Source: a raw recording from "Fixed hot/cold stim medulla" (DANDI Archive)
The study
The authors ask how neurons of the medulla represent hot and cold. Optical planes through the hindbrain of live larval zebrafish were recorded one after another, each during its own run of the same roughly 18 min temperature sequence.

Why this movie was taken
It is one plane (index 12) of that series, not chosen for what it shows. Fish 73, 6 days post fertilisation, nac -/-; Elavl3-H2B:GCaMP6s. The indicator sits in neuronal nuclei; each small spot is a nucleus, brighter when its neuron is active. One grey panel, aimed at the medulla; neighbouring regions may be included, and the view may be rotated or mirrored. 171 frames, 0-1068 s, each a 6.3 s average of 15 raw frames, so faster events are blurred; 0.893 µm per pixel; smoothed, fixed contrast, no motion or bleaching correction. Speckle is photon noise; focus can drift. Approximate water temperature: 24.8 °C to 37 s; 20.5 by 83 s; 24.2 by 112 s; 28.6 by 167 s; 31.9 by 224 s; near 31.3 to 315 s; 20.8 by 425 s; 19.3 by 505 s; 23.9 by 552 s; 25.2 by 632 s; 30.2 by 669 s; near 30.8 to 736 s; 26.0 by 818 s; 24.8 by 872 s; 20.5 by 926 s; 19.3 by 975 s; 26.7 by 1016 s; 26.0 by 1056 s; 27.6 at the end.

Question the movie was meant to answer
Does nuclear fluorescence in this plane change with water temperature, and if so where, when and in which direction?

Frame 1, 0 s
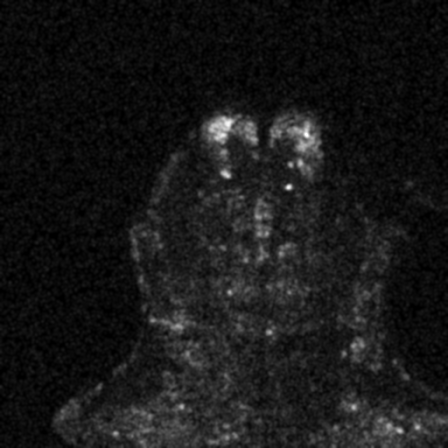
The system is the hindbrain of a living larval zebrafish, where thermal information from the skin is turned into signals that can guide swimming. Work elsewhere in larval zebrafish suggests that trigeminal neurons sense temperature on the head and send axons into the hindbrain, where neurons can follow absolute temperature or its rate of change, raising or lowering their firing. Firing lets calcium into the cell and on into the nucleus, where H2B-GCaMP6s brightens and then fades over seconds, so this reporter follows sustained activity better than single spikes. Repeated heating and cooling phases will test whether any response recurs, and in which direction.

The water is steady near 24.8 °C. The brain tapers toward two bright, paired arcs of packed nuclei around dark cores and widens at the opposite end, so the arcs mark the caudal end of a ventral plane. They are probably the inferior olive, though no marker here confirms it. The dark cores and flanking bands are probably neuropil, which lacks nuclear label. Rostral to the arcs lie a few intense single nuclei, a short midline column and dimmer, scattered cells; a thin line of nuclei marks the medulla's lateral edge. One frame cannot separate activity from expression, nuclear density or depth, so brightness here does not yet mean temperature tuning.

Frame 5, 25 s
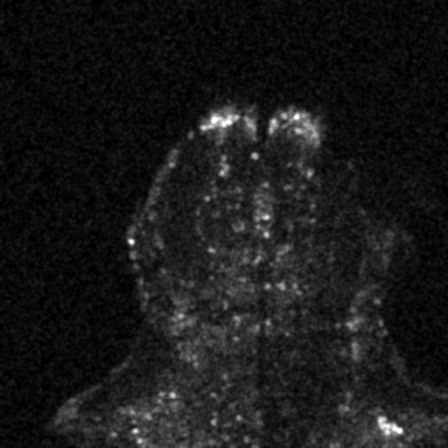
The hindbrain is still at its steady-temperature baseline near 24.8 °C, so most of the change cannot be a response to temperature. It comes chiefly in the first 6 s and affects many groups together: the paired caudal arcs get thinner, the intense nuclei just rostral to them fade, and other nuclei appear between the arcs and in a bright rostral lateral cluster. A shift in depth explains this better than simultaneous firing and silencing, because the 0 s pattern matches the neighbouring imaging plane of this fish better than it matches this plane a few seconds later. The tissue was probably still settling by up to about one plane, so the state at 0 s is a poor reference.

From 13 s the same nuclei can mostly be followed. A few at the rostral end of the midline column are brighter by 13–19 s, and one nucleus on the medulla's lateral edge brightens by 19–25 s and stays bright. Spontaneous activity could do this, but residual settling could mimic it. The reporter is neuronal, so the edge nucleus probably belongs to a neuron too.

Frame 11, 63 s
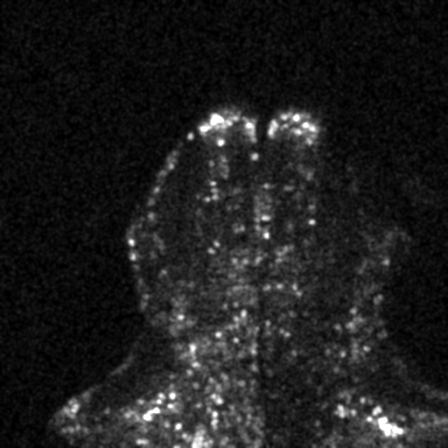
As the water cools from 37 s to roughly 22–23 °C, many neurons raise their nuclear calcium, most clearly in the rostral part of the plane. Nuclei there brighten progressively on one side of the midline, where the regional signal gains more than half between 38 and 63 s, and in the lateral cluster opposite. Nuclei in the caudal arcs strengthen from about 44–50 s. Cold-activated input relayed from sensory neurons could produce such a sustained rise, as H2B-GCaMP6s integrates firing over seconds.

Some rostral nuclei were already gaining by 31–38 s, before or just at onset, so part of the early rise may be residual settling or spontaneous activity. Nuclei along the lateral edge brighten too; because the label is neuronal, this may be part of the same response rather than a sign of movement. The position of the tissue changes by less than a micrometre, and the summed signal of the brain grows, which a mere exchange of cells by slow drift would not readily do. Recurrence on the next cooling is the test.

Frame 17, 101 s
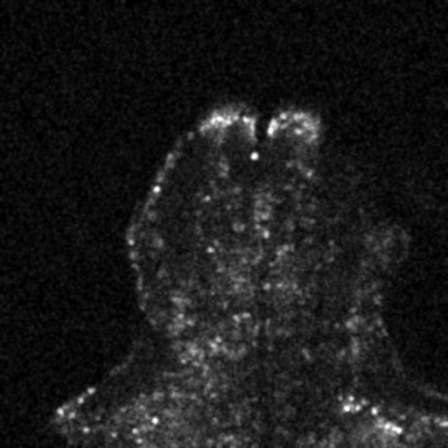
The rostral neurons reach their peak as rapid cooling ends, then lose signal within seconds as the water rewarms. Their nuclei, with those in the mid-hindbrain and lateral columns, are strongest at about 75–82 s, near 20.5 °C, when total brain signal is about 60% above its level before cooling. They drop by 88 s and have mostly merged into haze by 94–101 s, at roughly 22–23 °C. A trio and a pair of single nuclei on one side of the mid-medulla peak at 82 s and fall together with them. Falling cold-driven firing, followed by indicator decay, fits this timing best, because the summed signal falls and the pattern changes gradually rather than being swapped for an equally bright one.

A small depth or sideways drift probably contributes: a nucleus further caudal on the lateral edge becomes bright while others fade, and different cells stand out along the rostral edge. Such movement could follow temperature, so reversal on its own is weak proof.

The single nucleus rostral to the arcs has no clear temperature relation yet: it is bright at 38–50 s, dimmer to 94 s and flares again at 101 s.

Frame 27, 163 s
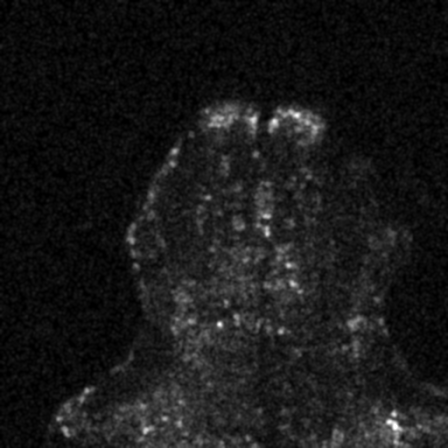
Warming excites a few identifiable hindbrain neurons, while the cold-associated groups keep fading. One nucleus in the rostral hindbrain beside the midline brightens with the rewarming, is strongest near 119 s, fades by 138 s on the 24.4 °C plateau, and brightens again from 151 s to a peak at 163 s on the next ramp. A neighbour across the midline brightens to 144 s. Two nuclei on one side of the mid-hindbrain, just rostral to the midline column, are faint at 138 s and bright by 163 s, near 28 °C. All hold position among steadier neighbours, so heat-driven firing is likely, probably tied to rising temperature rather than warmth itself, since the first fades on the plateau.

A separate, brief bilateral event falls at 151 s, near 26 °C. A transverse mid-hindbrain band gains about 40–50% in one sample together with rostral medial and lateral groups, and nearly all of it is gone by 157 s. Shared drive, perhaps accompanying a swim attempt or arising spontaneously, could produce it. The midline column holds its signal and the tissue moves by well under a micrometre, favouring real activity.

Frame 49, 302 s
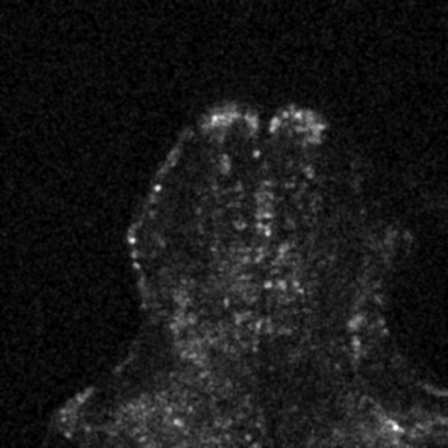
A small one-sided group of hindbrain neurons fires on two heating ramps and falls silent on the hot plateau after each. Its nuclei, just rostral to the midline column, go on brightening to about 176 s, as the ramp to 28.6 °C ends, and are faint again by 195–201 s although the water stays near 28.8 °C. They return at 207–214 s, within about 15 s of renewed heating, peak at 226–232 s near 32 °C with additional neighbours recruited, and are back at baseline by 251 s although it stays near 31 °C. The midline column does not change with them, so a real calcium response explains this better than new cells entering the plane. Neurons driven by the rise in temperature, or by a rapidly adapting heat input, would behave this way; a steady readout of absolute heat would not.

The lone nucleus farther rostral across the midline does the same, rising with the second ramp to 226 s and fading by 245 s, which supports its reading as a heating-responsive neuron.

Most neurons here show no sustained response to hot water. Two nuclei on the lateral edge brighten late in the plateau, through activity or slow depth drift.

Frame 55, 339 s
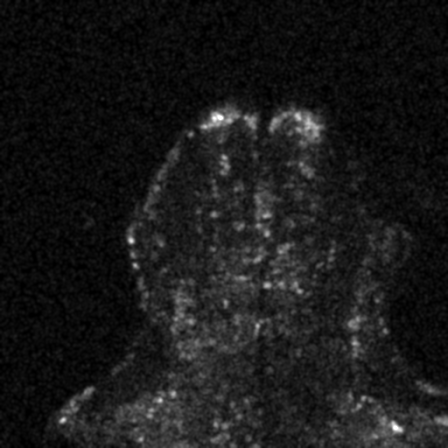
A small cluster of neurons just rostral to one caudal arc shows a brief calcium rise as cooling from hot water begins, while most cells stay near their hot-plateau level. Its nuclei, already faintly visible, brighten by 320 s, about 5 s after the plateau ends, peak near 327 s and fall again by 333 s although the water keeps cooling toward roughly 29 °C. The midline column stays put, so a real transient is likely. It could signal the start of cooling, perhaps through rate-sensitive input, but it is one-sided and single, so spontaneous firing remains possible; the next plateau's end at 736 s will test it.

A row of nuclei in a rostral lateral cluster flares at 320 s and is mostly gone one sample later, a brief event without an obvious link to temperature.

By 339 s a few nuclei in the arc on the cluster's side become intense, possibly cold-driven. A lateral-edge nucleus fades at 333–339 s, through falling activity or slight drift. The single nucleus rostral to the arcs dims from 314 s, before appreciable cooling.

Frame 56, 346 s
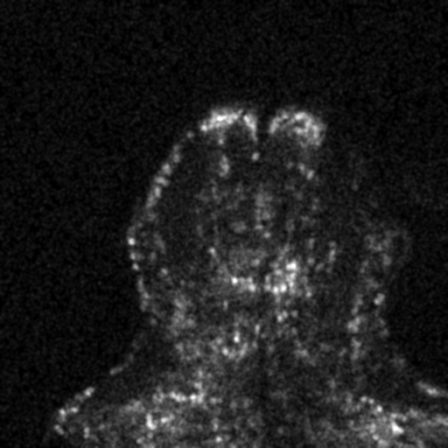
Mid-hindbrain neurons on both sides of the midline fire together within one sample, as the water cools through roughly 28 °C. Two clusters facing each other across the midline about double their nuclear signal, joined by rostral medial and lateral groups, the lateral columns and the caudal arcs, and total signal across the brain rises sharply. So large a net gain points to shared synaptic drive rather than an exchange of cells.

The pattern resembles the 151 s event, which came during warming near 26 °C, and it also includes the one-sided group that fired on heating. Its return during cooling argues against a simple warm or cold code. The neighbouring plane of this fish, run through the same temperature sequence, shows no such event at this phase. A swim-related or spontaneous network burst fits better, though no behaviour is visible here.

The tissue also steps about 1 µm along the body axis in this sample, as a swim attempt might cause. The midline column loses contrast and some new nuclei appear, so a small part of the pattern is probably different cells coming into focus. The intense arc nuclei become less distinct as the whole arc brightens, so their cold-driven reading is unsettled.

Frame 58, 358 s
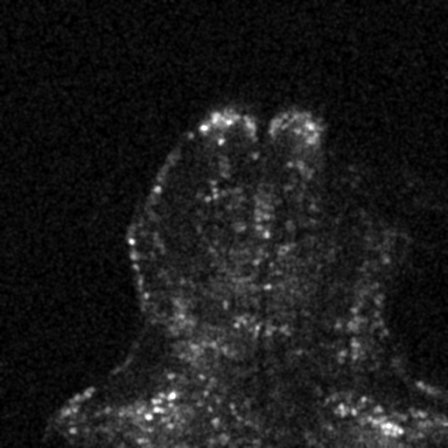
The joint burst moves rostrally and then fades within about 12 s, while the water keeps cooling to roughly 27 °C, so these neurons do not encode cold in a sustained way. At 352 s the mid-hindbrain clusters are already falling, one more strongly than the other, but the rostral medial and lateral groups on both sides are near their peak, so total signal is even higher than at 346 s. By 358 s the mid-hindbrain is back at baseline, while the rostral groups keep roughly a third of their gain. Activity spreading through a hindbrain motor or arousal circuit could produce such a sequence, and losses of this speed fit the decay seen here after the heat responses.

The tissue does not return to where it was: after the event the pattern stays different from that before 346 s and matches the following frames, as if the small displacement had stuck. The midline column regains contrast and cells on the lateral edge change within this new position. The shift can therefore explain lasting replacements of cells, but not the brief rise and fall.

Several nuclei rostral to one arc stand out by 358 s, with activity and refocusing both possible.

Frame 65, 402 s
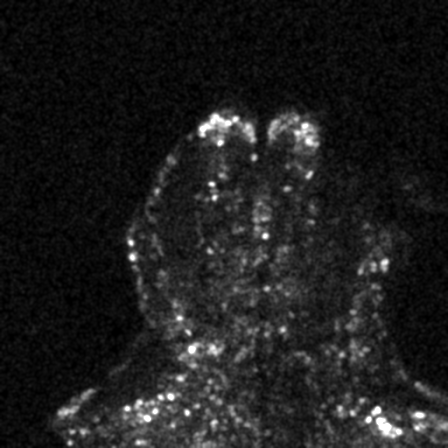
As the water cools from about 27 to 23 °C, several groups of neurons gradually gain nuclear calcium signal, unlike the brief burst at 346 s. The caudal arcs strengthen from 371–377 s. A lateral cluster on one side, barely visible before then, emerges at 377 s and keeps brightening to 402 s, as do rostral nuclei on both sides and the trio of single nuclei in the mid-medulla. Sustained cold-driven firing, integrated by H2B-GCaMP6s, could produce this slow rise. Its broad resemblance to the first cooling, with the trio and rostral groups recurring, supports a repeatable link with cooling, though I cannot match every nucleus.

The midline column's rostral nucleus, the single nucleus rostral to the arcs and a nucleus on the lateral edge also brighten. These are neurons too, so they may share the response, but a slow, temperature-linked displacement of a micrometre or so accompanies the cooling and may contribute. Cooling also makes GFP-based indicators slightly brighter, but not this selectively or this much. The single nucleus brightening in the cold further weakens its warm reading.

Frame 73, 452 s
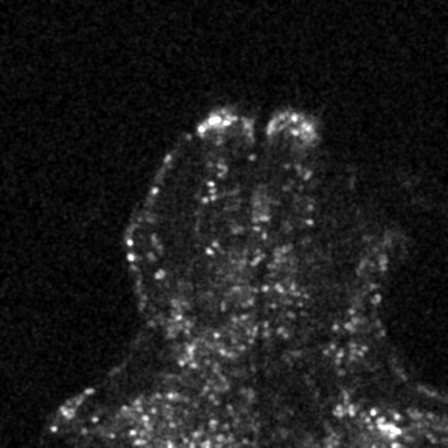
The cold-associated neurons peak as rapid cooling ends, then lose only part of their signal while the water stays cold. The rostral nuclei are strongest at 414–421 s, when total brain signal is again about 50% above its level before the first cooling. They dim from 427 s, and by 446–452 s the rostral medial group has given up roughly 40–45% of its gain although the water keeps falling slowly, from about 21 to 20 °C. The lateral cluster opposite weakens as well. A response that peaks with the rate of cooling and settles to a lower level suggests adapting cold input, or a mixture of rate-driven and sustained cells.

Other neurons behave differently. A nuclear pair just inside the lateral edge flares to about five times its usual level by 427 s, then declines by about a third to 452 s. The transverse mid-hindbrain row gains from 408–440 s and persists, and the trio and pair of single nuclei stay bright throughout, as a sustained cold readout would.

Slow drift may add to this, as the midline column's rostral nucleus fades and the arcs change in composition, but bright lateral-edge nuclei keep their places.

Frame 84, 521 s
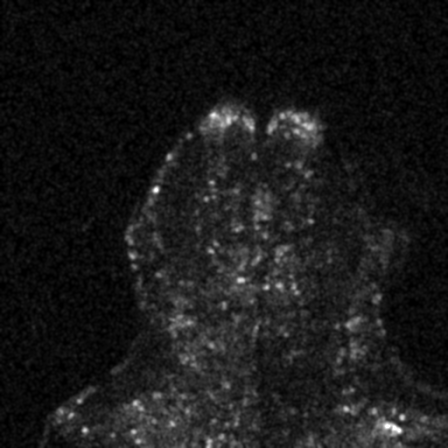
Several neuron groups keep their nuclear calcium signal near the cold minimum, then lose it as rewarming begins. A trio of nuclei on one side of the medulla and a pair farther rostral stay bright and in place to 496–502 s, weaken by 509–515 s and are much fainter by 521 s, as water rises from 19.3 °C at 505 s to about 21 °C. The nuclear pair inside the lateral edge holds steady at about three times its usual level from 458 to 502 s and drops with them. Sustained cold-driven firing that ends on warming explains this well; all three groups also rose in the first cold and fell on the first rewarming.

The rostral groups continue their slow decline through the cold and return almost to baseline by 521 s, so they carry a more strongly adapting signal. The transverse mid-hindbrain row also loses most of its gain on rewarming, though its nuclei remain distinct at 521 s.

Two lateral-edge nuclei dim too, in step with the rest. Slight movement may sharpen these losses, but no abrupt shift accompanies them. One nucleus across the midline from the row brightens by 521 s; it is a possible warming-onset response, but a single appearance could be refocusing.

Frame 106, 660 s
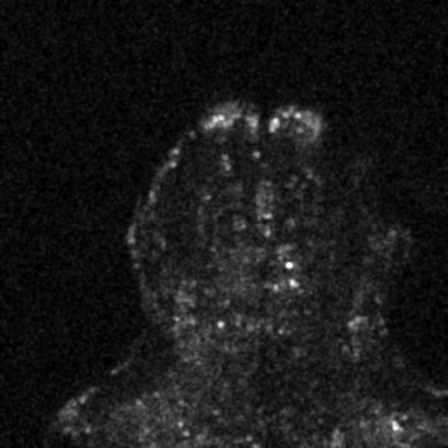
During rapid heating, the one-sided mid-hindbrain group switches on for a third time. At least three of its nuclei, just rostral to the midline column, are inconspicuous at 647 s, intense by 653–660 s near 28–29 °C, and lie where the group fired on the ramps at 163–176 and 214–232 s. The midline column holds its place and shape, so heat-driven firing is much more likely than refocusing. Its members stayed silent during the rewarming from 19 to 24 °C, so they seem to need rising temperature in water already above roughly 26 °C.

A second kind of neuron responds to that milder rewarming as well. The lone nucleus farther rostral, across the midline, brightens from 528 s, peaks at 540 s near 23 °C, fades by 559 s as warming slows, and rises again from 635 to 660 s. A neighbour across the midline and two nuclei in the rostral lateral tissue also rise near 540–553 s. Because the lone nucleus had brightened on each earlier warming ramp, it probably signals warming over a wide range.

Most other neurons evoke little change. The transverse row and the nucleus opposite it mostly fade by 547 s, and a lateral-edge nucleus fades by 616 s.

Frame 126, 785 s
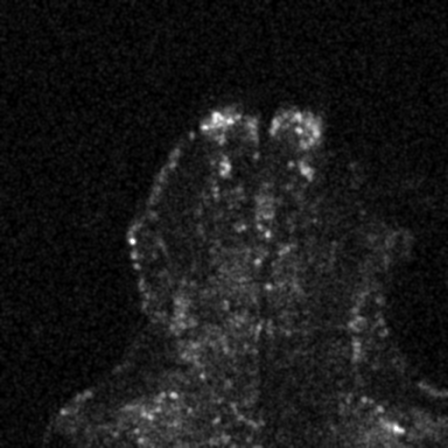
The heat-driven neurons adapt again on the hot plateau. The one-sided mid-hindbrain nuclei peak at about 660 s, before the ramp ends at 669 s, still hold more than half their signal at 678 s, and are near baseline by about 705–715 s although the water stays near 30.8 °C. The lone nucleus across the midline stays high to 678 s and is gone by 691 s. Like the earlier ramps, this fits neurons driven by heating itself or by an adapting heat input, rather than by steady heat. Another rostral nucleus stays intense early in this plateau but did not do so on the first.

As cooling begins, caudal neurons gain calcium signal. The cluster just rostral to one arc creeps up from 741 to 760 s, then roughly doubles by 779 s, about 16 s after fast cooling starts and near 29 °C. It also rose soon after the first hot plateau ended, near 30 °C, so a link to cooling out of hot water is now better supported, though this rise lasts longer. The opposite cluster follows by 785 s, and the arcs strengthen from 772 s.

A lateral-edge nucleus brightens from 722–728 s, before cooling, so not every gain is temperature-driven.

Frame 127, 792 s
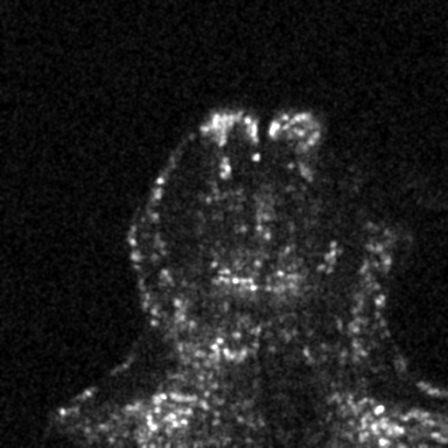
Mid-hindbrain neurons on both sides of the midline fire together again within one sample, as the water cools through about 27.5–28 °C. A transverse row roughly doubles its nuclear signal, a looser group facing it brightens, and rostral medial and lateral groups on both sides almost double as well, raising total signal across the brain by about 40%. This closely resembles the late part of the event at 346–352 s, so largely the same neurons seem to be recruited. A similar burst during warming at 151 s, and its absence at this phase in the neighbouring plane of the same fish, favour shared swim-related or spontaneous drive over a cold code.

The tissue moves about 1 µm along the body axis in the same sample, perhaps from a swim attempt, and lateral cells sharpen, so a few nuclei may be new to the plane. But the midline column keeps its contrast and its nuclei keep their places, and a mere exchange of cells would not raise total signal this much; most of the rise is therefore probably calcium.

The single nucleus rostral to the arcs becomes intense at the same moment. One of the two clusters behind it has already faded a little, while the other stays strong.

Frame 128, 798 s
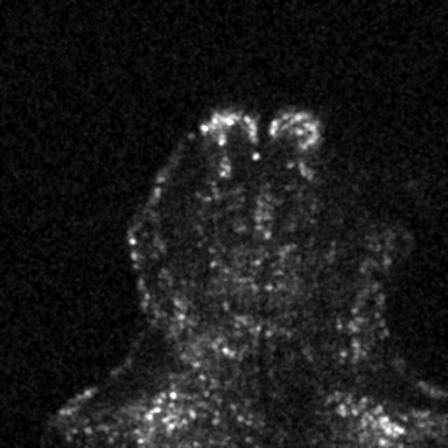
The joint burst decays while the water cools by only about half a degree, to about 27 °C, so these neurons are not holding a readout of cold. The transverse row and the group facing it fall almost to baseline within one sample, but the rostral medial and lateral groups on both sides still keep about 40–60% of their gain, and the caudal arcs keep even more.

Total excess signal roughly halves in this sample. The heat-driven neurons lost signal at about the same rate after their firing stopped at 232 s, so such a fall is compatible with H2B-GCaMP6s decay after a short burst and needs no return movement. The row's faster loss may mean that its firing ended earlier within the previous sample, or that slight movement took some of its nuclei out of focus; the tissue does shift back by part of its 1 µm step. The pattern that remains differs from the one before 792 s, so a small part of the displacement probably persists.

Two nuclei next to the row hold position and stay visible. The single nucleus rostral to the arcs also stays intense, more slowly declining than the row, as its own activity or residual refocusing could produce.

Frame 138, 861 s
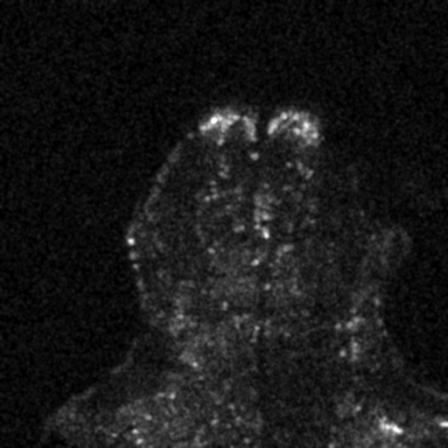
Slow cooling, from about 27 to 25 °C, recruits no broad neuronal response in this plane; most groups lose or only hold nuclear calcium signal. The rostral medial group left bright by the 792 s event is back at baseline by about 810 s, and the rostral lateral clusters dim progressively to 861 s, as expected from H2B-GCaMP6s decay after activity. Several nuclei on the caudal lateral edge fade too. The caudal arcs stay bright, while the cluster rostral to one of them weakens mainly after 842 s.

The lateral and rostral gain seen during the cooling to 23 °C does not recur here, so those cells may need faster or deeper cooling; the drop toward 20.5 °C by 926 s will test this.

The single nucleus rostral to the arcs loses its intensity by 816 s, so its rise was brief, and it brightens more modestly from 842 s. The midline column's rostral nucleus holds position and strengthens only slightly by 861 s, making it a weak cooling candidate.

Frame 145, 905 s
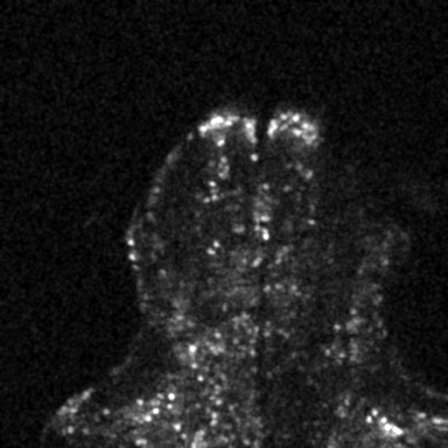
Faster cooling is accompanied by a third gain in nuclear calcium signal among rostral hindbrain neurons, which bears out the test set at 861 s. They change little as the water slowly approaches 24.8 °C. Those on one side of the midline then brighten from about 880 s, clearly by 892 s near 23 °C, and have gained more than half by 905 s near 22 °C. Because the same region gained in both earlier rapid coolings, cold-driven input, perhaps rate-sensitive, is likely. The lateral cluster opposite shows only a slight gain so far.

The trio and pair of single nuclei in the mid-medulla rise again from about 892 s, as they did in the two earlier cold phases, and the caudal arcs strengthen. These are the same nuclei in the same places, which argues for activity.

Temperature-linked movement in depth still accompanies the response: the tissue creeps by less than a micrometre as cooling proceeds and a second nucleus on the lateral edge becomes distinct. That nucleus may instead be a neuron sharing the response. Whether the rostral signal falls as cooling slows after 926 s will test rate sensitivity.

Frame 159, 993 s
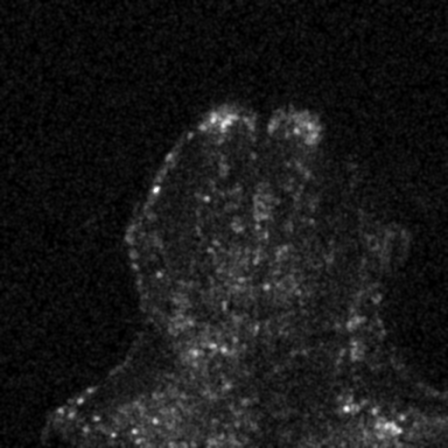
Two kinds of cold-associated signal separate as the water nears its minimum. The rostral neurons peak at 923–942 s, as rapid cooling ends at 926 s, then decline while it is still cold, losing nearly half their gain by 967 s. Adapting cold input, or rate-driven firing added to a smaller sustained part, fits better than a steady cold readout. The lateral cluster opposite, slow to start, also gains by about 929 s.

The nuclear pair just inside the lateral edge builds to more than four times its usual level by 929–936 s, the mid-medulla pair peaks near 942 s, and the transverse mid-hindbrain row is strongest at 948–967 s. These hold most of their signal to about 973 s, then fall together as rewarming begins at 975 s and are mostly gone by 993 s, near 22–23 °C. The same pairs and row rose in the previous cold and fell on rewarming, so a sustained cold response ended by warming is the best reading.

The tissue moves by about a micrometre as rewarming starts, and a nucleus further caudal on the lateral edge brightens, so movement probably exaggerates the final loss. But total brain signal falls too, as it did in both earlier rewarmings, so displacement alone is not a good explanation.

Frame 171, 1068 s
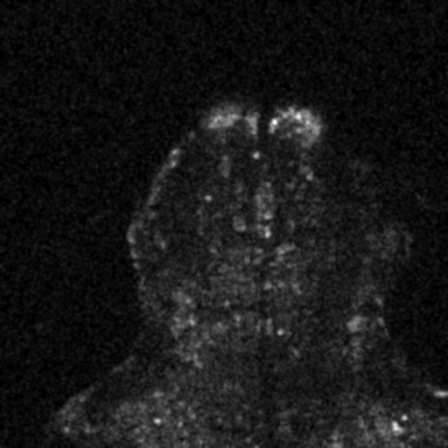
Rapid rewarming, from about 22–23 °C to 26.7 °C by 1016 s, again excites the few neurons that signal warming, while the cold-associated groups fall to their lowest level. The lone nucleus beside the midline in the rostral hindbrain brightens from 999 s, is strongest at 1011–1017 s and fades as the water levels off and cools. It has now done this on all six warming ramps, between about 20 and 32 °C. A neighbour across the midline peaks near 1024 s, and two rostral lateral nuclei near 999–1005 s, each with responses on earlier ramps. So repeatable a response in single nuclei that hold position is hard to explain by movement.

The one-sided mid-hindbrain group stays silent despite equally fast heating. It fired on all three ramps that went beyond 28 °C and on none that ended at or below 27 °C, so it seems to need both rising temperature and already warm water.

The single nucleus rostral to the arcs and the midline column's rostral nucleus brighten near 1005 s, weaken by 1017–1043 s and return by 1055–1068 s. This could be refocusing or activity unrelated to heat.

Overall, a broad rise on rapid cooling and a sparse, adapting response to heating are both repeatable, though small movements remain uncorrected.

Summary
In larval zebrafish, temperature signals from skin reach the hindbrain, where neurons can follow temperature or its rate of change. Nuclear GCaMP6s reports their sustained calcium rises here, in a ventral plane whose paired arcs mark the caudal end. During each rapid cooling (37–83, 315–425, 872–926 s) many neurons gained signal, most strongly in the rostral hindbrain, and brain signal peaked about 50–60% above its first baseline. It then partly declined while the water stayed cold, so adapting or rate-driven cells are probably mixed with sustained ones. A few single nuclei and a pair inside the lateral edge kept most of their signal until rewarming. Heating recruited few cells. One rostral nucleus brightened on all six warming ramps, and a one-sided mid-hindbrain group on the three that went beyond 28 °C (peaks near 176, 226 and 660 s); both faded on the plateaus. Brief bilateral bursts at 151, 346–352 and 792 s came during both heating and cooling, perhaps through shared motor or arousal drive. Small movements occurred throughout, including a settling in depth in the first 6 s.

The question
Yes, fluorescence in this plane changes with temperature, mostly upward on cooling. The gain is broad: rostral hindbrain on one side most, then the lateral columns, mid-hindbrain and caudal arcs. Signal is lowest, about 10% below the first baseline, on the hot plateaus. Upward responses to heating are local, brief and repeatable, in one mid-hindbrain group rostral to the midline column and a few rostral nuclei. The cooling rise recurs three times here and in other planes and fish given the same kind of sequence, so displacement of this plane alone is a poor explanation. Neural tuning is likely but not proven cell by cell, because tissue shifts of 1–3 µm follow temperature, the indicator itself is temperature sensitive, and nothing was motion corrected.

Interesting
First, two kinds of heating cell seem to exist: one signals warming from about 20 °C upward, the other only warming in water already above roughly 26 °C. Confidence is high that their calcium rose, since the nuclei hold position and respond on repeated ramps; moderate on tuning; low on cell identity. Varying ramp speed and starting temperature while recording tail movements would separate rate, threshold and motor output.

Second, the bilateral bursts recruit largely the same groups and may be swim-related. Confidence is fairly high that calcium rose, because brain signal jumps by up to about 40% and then roughly halves every 6 s after the burst, as after the heat responses. It is low for the cause: about 1 µm of movement accompanied two of them. They are not locked to temperature, since the neighbouring plane lacks them at those phases. Fast volumetric imaging with tail or motor-nerve recording would test it.

Third, cooling evokes both a peak at the end of the ramp and a lasting part. This could be two cell types or one adapting input. Confidence is moderate. Holding the water at several cold levels after ramps of different speed, with a calcium-insensitive nuclear reference, would distinguish them and expose any depth shift.

